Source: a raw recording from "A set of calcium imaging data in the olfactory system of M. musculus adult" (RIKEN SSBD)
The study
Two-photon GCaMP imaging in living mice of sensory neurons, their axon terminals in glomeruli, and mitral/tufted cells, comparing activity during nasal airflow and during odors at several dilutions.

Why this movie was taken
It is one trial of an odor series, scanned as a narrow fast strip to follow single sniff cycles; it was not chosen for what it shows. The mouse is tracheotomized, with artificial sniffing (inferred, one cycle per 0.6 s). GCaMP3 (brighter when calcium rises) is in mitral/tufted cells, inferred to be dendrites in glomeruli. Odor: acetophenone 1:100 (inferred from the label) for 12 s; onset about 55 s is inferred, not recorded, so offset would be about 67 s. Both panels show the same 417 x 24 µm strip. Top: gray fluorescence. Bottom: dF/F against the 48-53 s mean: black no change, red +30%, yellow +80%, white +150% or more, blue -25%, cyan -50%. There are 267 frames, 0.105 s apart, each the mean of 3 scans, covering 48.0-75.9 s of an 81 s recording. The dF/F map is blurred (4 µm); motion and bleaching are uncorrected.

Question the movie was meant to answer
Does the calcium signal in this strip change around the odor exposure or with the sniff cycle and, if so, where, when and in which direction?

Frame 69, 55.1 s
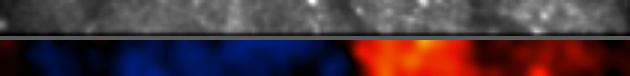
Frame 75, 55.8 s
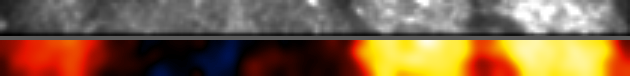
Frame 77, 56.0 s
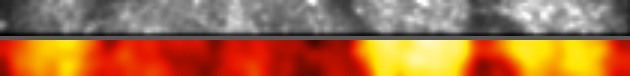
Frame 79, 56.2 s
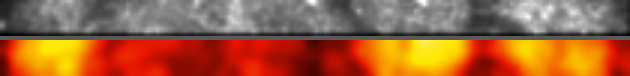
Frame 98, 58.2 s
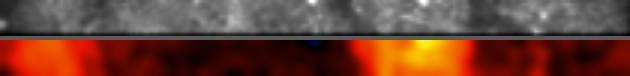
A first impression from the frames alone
One odor pulse gives three adaptation speeds: about 1-2 sniffs, about 11 sniffs, and the whole exposure. Tufts beyond the second gap exceed 100% by 55.6 s, are only weakly raised by 56.7 s and are near baseline by 57.5-59.1 s, so they respond almost only to odor onset. Tufts between the gaps shrink sniff by sniff and stop near 61.9 s. Far-end tufts pulse until about 67.5 s. The two strongest responders fade first. My notes report the same order in four trials. Other work links strong drive to adapting glutamate input (PMC8059884). That receptor affinity sets this order is my inference. Two territories of similar peak, about 110%, still differ several-fold in decay, so peak size alone does not predict the rate.

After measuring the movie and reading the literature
Neighboring smell units adapt at different speeds
During one steady 12-second odor, three neighboring patches of one mouse's olfactory bulb start responding within about 0.2 s of each other, but one falls silent after about three sniffs, one after about eleven, and one continues until the odor stops, in the same order in 4 of 4 trials.

What causes the different rates is untested: sensory input was not imaged, no drug was applied, and no other dilution could be opened. What is seen is that three territories, probably separate glomeruli, stop responding to the same 12 s odor at different times, in the same order in 4 of 4 trials of one field.

Comparing the mean at 2.4-3.6 s with the first 1.2 s, without smoothing, the territory beyond the second gap (D) keeps -0.03 to 0.12 of its response, the one between the gaps (C) 0.53-0.56, and the far end (A) 0.98-1.09. D gives about three sniff responses, C 10-13, and A all 20 counted, ending near 67.5 s. A does weaken, to 0.49-0.77 of its early peak. Half-times give the same order with a 0.6 s mean, but unsmoothed sniff troughs blur the A-C difference. C also has a mild gradient, and D is slower in trial 16.

Could processing have made this? Averaging three scans and the 4 µm blur act alike on every territory; they soften the sniff peaks and spread signal into the gaps, but cannot create a seconds-long difference. The excerpt contains the whole inferred odor period, though it cuts off the late recovery. Clipping and movement are small, and a weak fourth territory (B) keeps its sniff rhythm throughout.

Peak size does not set the rate: C and D have peaks within 4% of each other in 3 of 4 trials, and D and A are similar in trial 20. The statement that the two strongest fade first holds in 3 of 4 trials and depends on an unmeasured detector offset. That receptor affinity sets the order was not tested; latency gives no verdict because half-peak and fixed-threshold measures disagree.

The likeliest account is adaptation specific to each glomerulus and odor, largely inherited from sensory input, with inhibition possible as an addition or alternative. The nearest opened paper, PMC8059884, shows adapting and sustained glomeruli for one odorant under artificial inhalation, with mitral/tufted calcium following the glutamate input. PMC8578712 and PMC8474650 show that bulb circuits can contribute.

The source paper was not found, so whether it plots this is unknown. What is left as new is one clean, repeated acetophenone example of a known kind. A late rise of C after odor, in 4 of 4 trials, is unexplained.

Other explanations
1. Inhibition in or between glomeruli silences D and C while their input continues. For: C lies at -0.01 to -0.06 late in the odor; PMC8578712. Against: that published effect is modest, and A also falls below baseline after odor, so drift may contribute. About 0.25 as main cause; may act together with input adaptation.
2. Affinity or near-saturation sets the order. For: adaptation is greatest at the highest concentration, notably in strongly responding glomeruli (PMC8059884). Against: equal peaks with very different decay. Peak is a poor proxy for affinity, so not excluded. About 0.25; it overlaps with the best explanation.
3. Different cell types or dendrite depths per territory. Untested. About 0.1.
4. Odor delivery declines and glomeruli differ in threshold. A full loss is excluded because A and B respond until about 67.5 s; a partial decline is not excluded, as delivery was not recorded. About 0.07.
5. Drift, focus, bleaching, clipping or display scaling: below 0.02 as main cause.
6. Indicator kinetics: may lengthen D's apparent decay, but cannot produce three rates unless expression differs strongly. Below 0.05.

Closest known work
Nearest opened paper: PMC8059884 (passages). Same: artificial inhalation, anesthetized mice, adapting, sustained and facilitating glomeruli to one odorant in one field, more adaptation at the highest concentration, matched M/T calcium. Differs: glutamate sensor with jRGECO1a, 4 s odor at 2 Hz in the concentration test, other odorants. Left as new: only this acetophenone example over a 12 s exposure, with the rates measured and the order repeated in 4 trials.
PMC8578712 (passages opened): postsynaptic block reduces adaptation modestly; bears on mechanism.
PMC8474650 (passages opened): output adapts more than input over repeated 3 s pulses.
PMC4585128 (passages opened): habituation after a 30 s odor, tested with later pulses, attributed to the periphery.
PMC3610170 (passages opened): M/T calcium dynamics in anesthetized and awake mice; no ladder of rates in the passages read.
PMC6666444 (Lecoq 2009): not available, known from its title and citations only.

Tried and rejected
My first report relied on half-times; these depend on smoothing and, for A in trial 20, on odor offset, so the unsmoothed ratio now leads. 'C is earlier, so affinity order is contradicted' was withdrawn after the fixed-threshold test. 'Small blocks share one rate' was narrowed for C, which has a gradient. D's late rise was withdrawn as special. Subtracting the second gap as neuropil kept C and D, but shortened A's half-time to 2.2-4.3 s; against a clean reading of A by that measure, though the gap carries blurred C and D signal. Exponential fits to A and B rejected as poor. Trials 17 and 15 could not be opened. The last search was refused at the limit.

